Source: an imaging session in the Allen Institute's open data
# Fast motion turns down four in five inhibitory neurons in one mouse's visual cortex

A strong visual stimulus is expected to recruit inhibition: more input arrives, excitatory cells fire more, and inhibitory cells rise to hold them in check. In the upper layers of this mouse's primary visual cortex, most inhibitory cells did the reverse. High-contrast stripes drifting past at eight cycles per second lowered the activity of 465 of 585 interneurons. Only 48 cells, most of them in the deeper half of the imaged tissue, became more active. Most interneurons were more active during very faint stripes, or a long spell of blank screen, than during the strong fast ones.

Contrast and speed both pushed this majority down, but in different ways. The effect of contrast lingered into the next stimulus. The effect of speed was larger, vanished within a second, and persisted when the mouse ran.

## The circuit and the experiment

Cortical interneurons release GABA and fall into a few families. Parvalbumin (PV) cells inhibit the cell bodies of excitatory neurons and tend to follow their average activity. Somatostatin (SST) cells inhibit dendrites, and also most other kinds of interneuron. VIP cells mainly inhibit SST cells (Pfeffer et al., 2013). Layer 1, at the surface, holds further types, including neurogliaform cells. Because interneurons inhibit one another, driving one family can silence the rest.

Here all the families were targeted together with the calcium indicator jGCaMP8s, in a four-month-old female mouse. Eight planes were imaged from 38 to 292 µm deep, spanning layer 1 and layer 2/3 in a column about 400 µm wide. The recording does not say which family a cell belongs to, and it includes no excitatory cells.

The mouse watched for an hour with no task or reward. It saw 1,092 striped patterns, or gratings, each drifting in one of eight directions for two seconds and followed by one second of grey. Two blocks varied contrast from 5 to 80% at a drift rate of 1 Hz. Two others held contrast at 80% and varied the rate from 1 to 15 Hz, or 25 to 375 degrees per second. Stripe width never changed, so speed cannot be separated from the rate of local flicker. On 28 trials the grating was left out, and six minutes of grey divided the session in half. The mouse ran only about 5% of the time. Results come from still periods unless running is mentioned.

Activity is given as the percentage by which fluorescence exceeds a cell's baseline (ΔF/F), and differences as percentage points. That baseline is a low level of activity and need not be silence. Values during gratings refer to their final second unless stated, and error ranges are standard errors across trials. The stored stimulus times ran 20 seconds early and were corrected. The contrast and rate of each trial were inferred from the order of its condition label, an assignment the responses support.

## 1. Suppression is widespread and deepest at 8 Hz

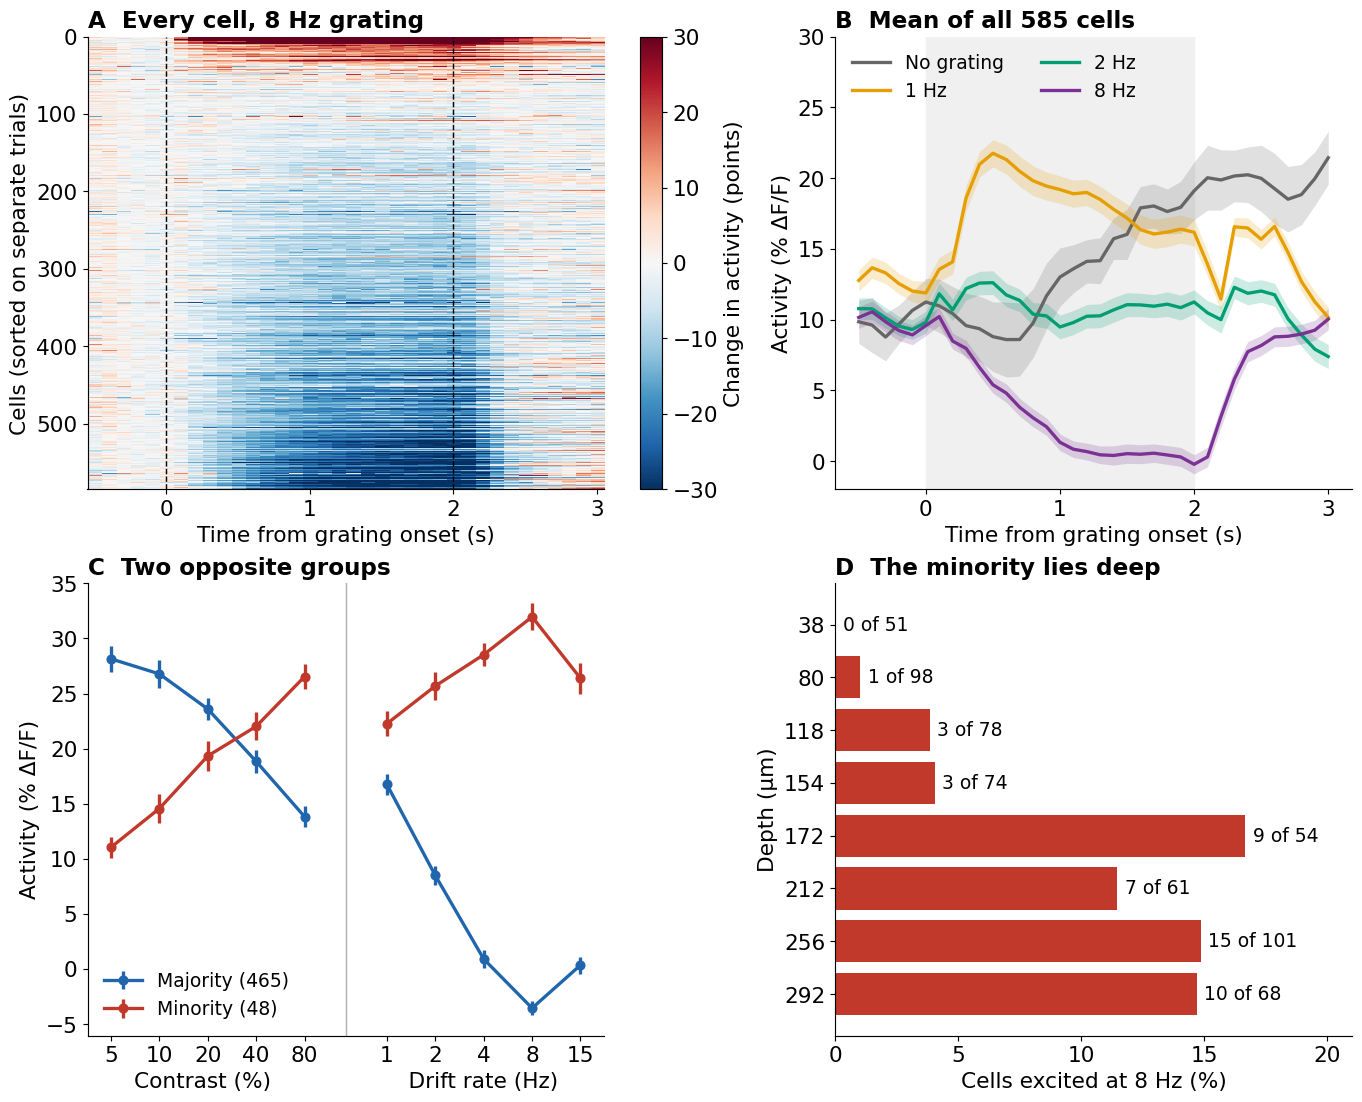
Mean activity across all cells was 17% during 1 Hz gratings, 11% at 2 Hz, 4% at 4 Hz and 0.5% at 8 Hz. It recovered slightly, to 4%, at 15 Hz. When the grating was left out, it reached 16% (panel B). At 8 Hz, 79% of cells fell significantly below their level just before the grating, by a median of 12 points. These cells are called the majority below. Of the 465, 392 were least active at exactly that rate.

The response was very repeatable. Of 443 cells suppressed in the first drift-rate block, 438 fell again in the second, about half an hour later (panel A). Measured against the few blank trials instead, 363 cells were significantly suppressed. The fall in fluorescence was half complete 0.54 seconds after the grating appeared, although estimated firing dropped within 0.2 seconds. It was half reversed 0.28 seconds after the grating ended.

That recovery is too quick to be easily explained by blood flow darkening the tissue. Nor was the fall created by correcting for the glow of surrounding fibres, the neuropil, since it was even more widespread without the correction. The neuropil itself dimmed everywhere, which suggests that inhibitory axons and dendrites were quieter too. Even so, 351 cell bodies dimmed proportionally more than their surroundings.

Suppression of some interneurons is well known. High-contrast gratings suppress VIP cells (Millman et al., 2020). With briefer 2 Hz gratings, Bugeon et al. (2022) found both excitation and suppression among VIP cells and the neurogliaform family. A further family, Sncg cells, was almost always suppressed, while responsive PV and SST cells were almost always excited. The surprise here is the extent. VIP cells make up only about a fifth of layer 2/3 interneurons (Mesik et al., 2015), yet at least 65% of cells were suppressed at every depth. The cells seen may over-represent some families, but several were probably falling together. One possible reason is that they lost a shared source of excitation, the local excitatory cells. In a strongly interconnected cortex, a suppressive stimulus can lower excitation and inhibition at the same time (Ozeki et al., 2009).

## 2. A deep minority does the opposite

The 48 cells excited at 8 Hz, the minority, were unevenly placed (panel D). They made up 14% of cells below 160 µm and 2% of those above, and none of the 51 cells in the top plane. They lay among suppressed neighbours. All 39 cells that qualified in the first drift-rate block rose again in the second. Their number ranged from 22 to 86 according to how much of the dimming neuropil was removed, but most lay deep at either extreme.

As a group, they mirrored the majority (panel C). They sat at about 6% on blank trials, climbed from 11 to 27% as contrast increased, and peaked at 32% at 8 Hz. They eased off at 15 Hz, just where the majority's suppression eased. Across the ten stimulus conditions, the two groups' means correlated at −0.92. This mirror image depends on the neuropil correction, without which the minority grew no brighter with drift rate. The minority reached half its rise in 0.24 seconds. It was not uniform: 32 of its cells favoured high contrast but 10 favoured low, and 13 were most active at 15 Hz.

Absence from the top of the cortex and a preference for strong gratings fit SST cells, although PV cells could be included. SST cells also have the right connections to suppress both excitatory cells and other interneurons. The tempting guess is that these few cells turn the rest down.

Single trials give that guess no reliable support. Across repeats of the same fast grating, the two groups' correlation lay between −0.3 and zero, depending on how strictly small movements were excluded, and was positive without the neuropil correction. In the contrast blocks they fluctuated together, at +0.50, perhaps through shared arousal. And the minority was about equally active at 2 and 15 Hz, yet the majority was 8 points lower at the faster rate. The minority may contribute to the suppression, but these data do not show that it causes it.

## 3. Most cells are more active at low contrast

At 1 Hz, the majority's activity fell steadily from 28% at the lowest contrast to 14% at the highest. These trials played no part in defining the group. Among all cells, 402 became significantly less active as contrast rose and 77 became more active.

This preference developed during the stimulus. Strong gratings gave a quick rise that peaked at about half a second and then faded. Faint ones gave a slow rise that lasted. The population reached half its early peak in 0.23 seconds at 80% contrast and 0.60 seconds at 5%. Some of that slow climb was recovery from the preceding grating, because activity also climbed on blank trials. The 5% grating exceeded a blank by only 6 ± 3 points.

The faint stripes were nevertheless being registered. The pattern across cells identified which of four orientations was on the screen in 82% of held-out trials at 5% contrast, where chance is 25%. Accuracy was 97% for strong 1 Hz gratings. At 8 Hz the suppressed cells alone still gave 69%, so suppression did not erase their information.

A plausible mechanism is an excitatory drive that is sensitive to faint patterns, followed by a slower suppression that grows with contrast. Opposite contrast preferences are established for VIP and SST cells (Millman et al., 2020). Here the preference for low contrast extended to about two thirds of all the interneurons seen.

## 4. A long grey screen releases the majority

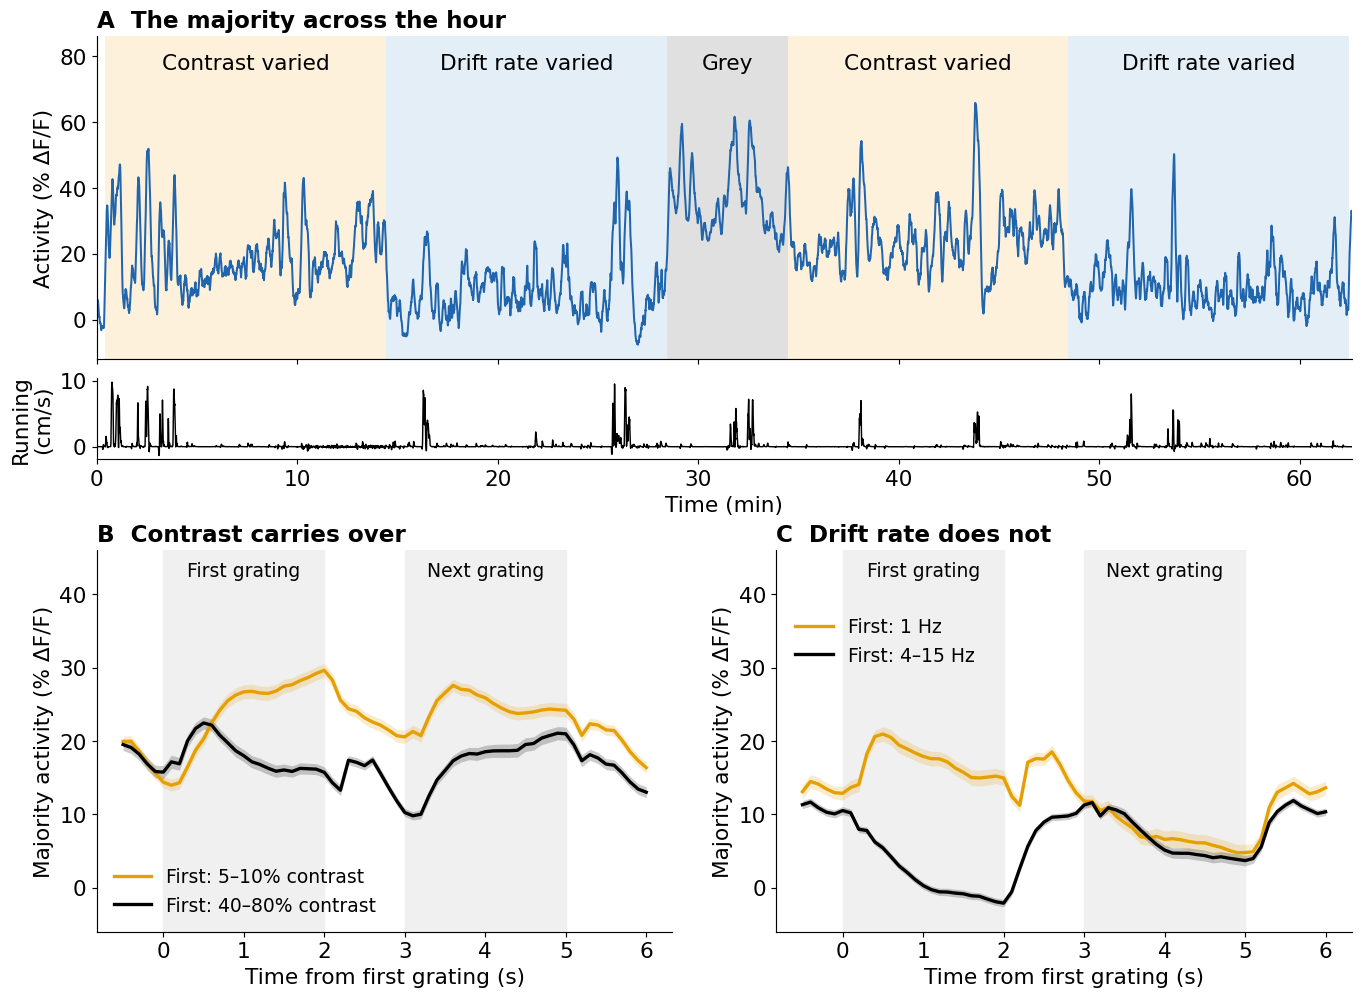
When the gratings stopped at mid-session, the majority rose over three to six seconds and stayed high, easing from about 40% in the first minute to 28% in the sixth (panel A). It averaged 33% with the mouse still, against 17 and 23% in the two contrast blocks and 6 and 9% in the two drift-rate blocks. The same rise followed the last grating of the session. The minority dropped to 4%. In all, 263 cells, or 45%, were more active on prolonged grey than in their average response to any contrast or rate.

The one-second gap between gratings was therefore far from a resting state. This changes what a response appears to be. The 80%, 1 Hz grating occurred in both kinds of block and brought the population to similar levels, 16 and 17%. In the contrast blocks, where the gaps were more active, it lowered 253 cells and raised 130. In the drift-rate blocks it lowered 129 and raised 254.

The simplest reading is that these cells are tonically active and that repeated gratings hold them down. One observation goes against it. In the 20 seconds before the very first grating, the majority sat at −2%, about as low as during 8 Hz drift, and it jumped when the gratings began. An empty screen alone may thus be insufficient. High activity may also need arousal or recent stimulation, or the screen may have differed at the start. No pupil measurement was available to help decide.

## 5. In the majority, contrast carries over to the next grating and speed does not

After a grating of 40 or 80% contrast, the majority was on average 7.4 ± 0.8 points less active during the next grating than after one of 5 or 10% (panel B above). Misaligning the trial order never gave more than 3.5 points. The effect was significant in 388 cells, appeared in both contrast blocks, and held whatever the next contrast was. It was mainly a lowered starting level, fading from about 10 points as the next grating began to 4 as it ended. By the grating after that it had shrunk to 1.7 points. The minority showed little of it, at under 3 points.

Fast gratings suppressed the majority far more than slow ones of the same contrast, yet left it no lower afterwards (panel C above). Activity during the next grating differed by only 0.2 ± 0.9 points according to whether the previous one had drifted at 1 Hz or at 4–15 Hz. The after-effect therefore depended on the contrast just seen, and not on how quiet the cells had just been. The minority did keep a brief trace of speed, entering the next grating about 11 points higher after a fast one.

Slowly clearing calcium may prolong the contrast effect but is unlikely to create it, because the gap between the curves narrowed after the grating ended and then widened again. Estimated firing was about a fifth lower early in the next grating, although that difference was gone by its final second.

Interneurons are known to adapt to high contrast over seconds, but not all in this direction: Heintz et al. (2022) found that most SST responses weakened while PV and VIP responses grew. The results here suggest two processes. One is a slow loss of drive after high contrast, perhaps from adapting excitatory inputs. The other is a speed-dependent suppression that lasts little longer than the stimulus.

## 6. The network rings when a strong, slow grating ends

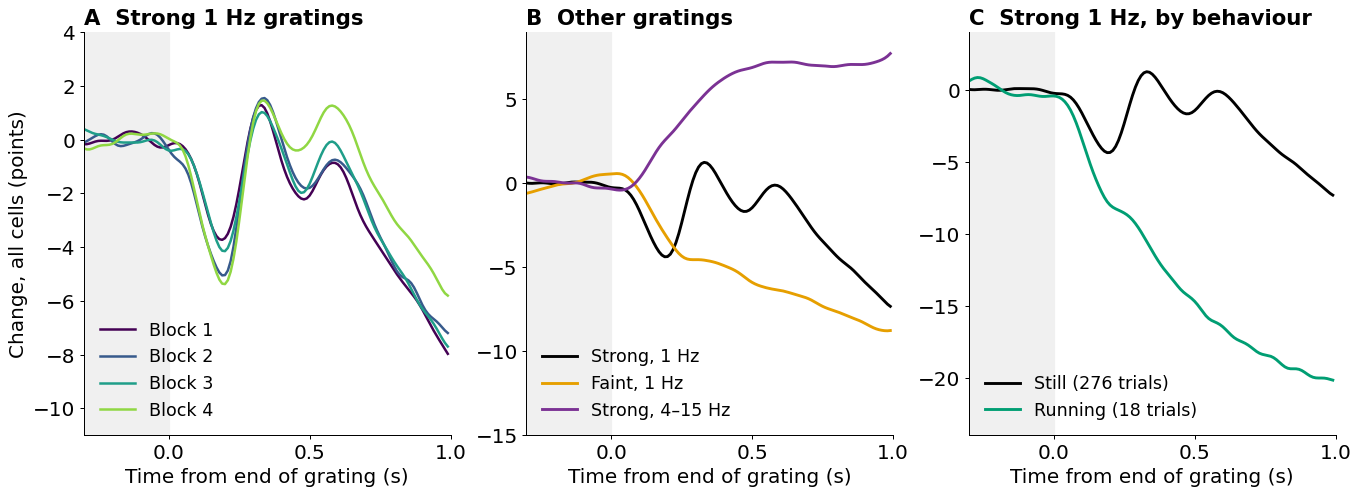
The disappearance of a 1 Hz grating of 40 or 80% contrast set off a stereotyped sequence. Population activity dipped at 0.20 seconds, peaked at 0.33, dipped again at 0.48 and peaked again at 0.57. The spacing of the peaks corresponds to about 4 Hz. Their times agreed to within 0.02 seconds across all four blocks (panel A).

The first rebound averaged 5 points and was significant in 391 cells, including 361 of the majority but only 8 of the minority. The second was significant in 143 cells. The neuropil rang too, so these counts may overstate how many cell bodies took part. In 152 cells the first rebound was proportionally larger than in the surrounding tissue.

Both peaks could be found on 43% of single trials, against 7% after faint gratings, 10% after fast ones and 4% after blanks. Fast gratings were followed by a smooth recovery (panel B). The ringing is therefore not a simple rebound from suppression, since the most suppressive stimuli produced little of it. It appeared on none of the 18 trials that ended while the mouse was running (panel C).

The rhythm was not confined to a grating's end. Bursts of it also arose during strong, slow gratings, at times that varied between trials and so averaged away. Fluctuations near 4 Hz were about 2.5 times as large late in these gratings as on prolonged grey, and nearly five times as large just after them. The onset of a 15 Hz grating also set off a few beats.

Visual stimuli are known to evoke 3–5 Hz voltage oscillations in mouse visual cortex (Einstein et al., 2017), and such rhythms have been linked to the loop between thalamus and cortex (Nestvogel and McCormick, 2022). The two beats seen here are probably a short burst of that rhythm, which the abrupt loss of input strengthens and brings into step. That identification rests on frequency alone, as no voltage was recorded.

## 7. Running boosts the response to slow motion and leaves fast suppression intact

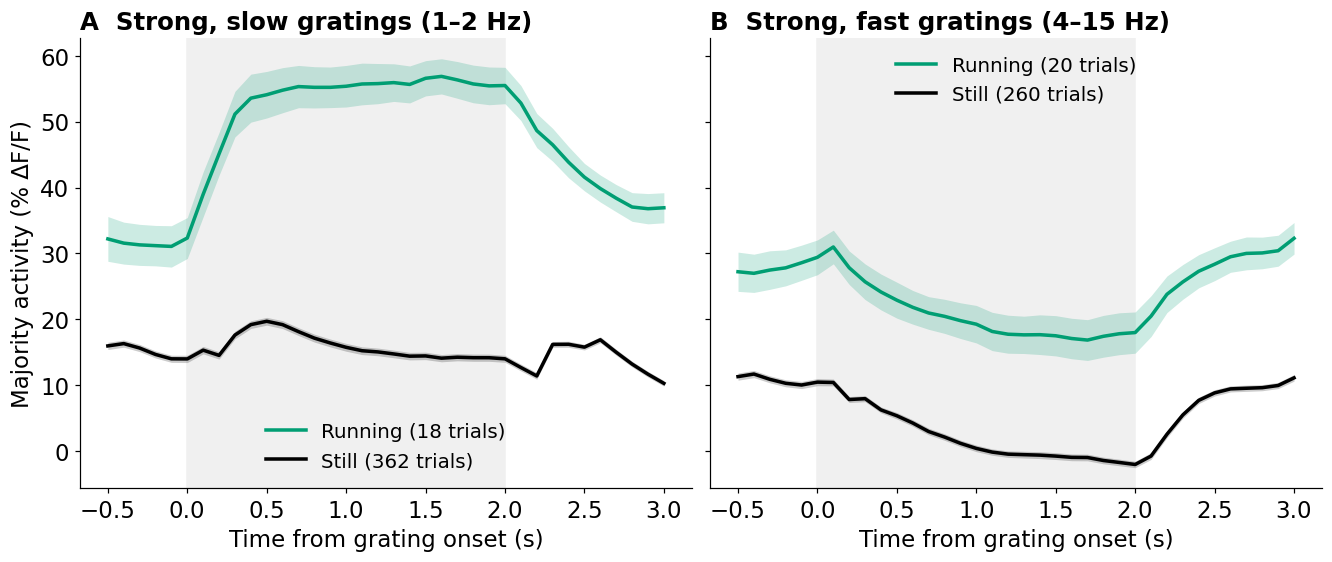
Running raised activity during gratings by about 30 points on average. It significantly increased 489 cells and decreased 13, and it lifted both groups. This agrees with earlier findings that locomotion activates VIP, SST and PV cells alike during visual stimulation (Pakan et al., 2016).

Its effect on the visual response depended on speed. In the still mouse, strong gratings at 1–2 Hz gave the majority a brief rise and no sustained change. In the running mouse they gave a sustained rise of 24 ± 4 points (panel A). This brought the cells to 56%, about the level they reached when the mouse ran in front of prolonged grey. Gratings at 4–15 Hz lowered the majority by 10 ± 3 points during running, much like the 11.5 points during stillness, though from a higher starting level (panel B).

These estimates rest on only 18 slow and 20 fast running trials, each set drawn from seven or eight bouts. However, the split between slow and fast exceeded every one obtained by shifting the running record in time, and it remained on trials when the mouse was already running before the grating began.

A plausible account is that arousal strengthens the excitation supplied by slow patterns, while fast patterns supply little excitation to strengthen. Running also doubled the minority's activity during fast gratings, from 29 to 61%. Most of that increase was present before the grating appeared, and the rise evoked by the grating grew only from 22 to 27 points. In both groups, then, running mainly lifted the level on which the response to fast motion rode.

## What this says about the circuit

In this column, a strong stimulus changed which interneurons were active. Prolonged grey and faint patterns favoured a large population spread through layers 1 to 3. Strong, fast patterns favoured a small, deeper one. If the deeper cells are SST cells, fast motion would shift inhibition towards the dendrites they target while withdrawing many other sources of it.

This is one session in one mouse, and calcium in cell bodies is not a measure of the inhibition that their targets receive. The proposed mechanisms do make testable predictions. Local excitatory cells should also be quietest near 8 Hz. And if the deep minority imposes that quiet, silencing it should release the other interneurons.

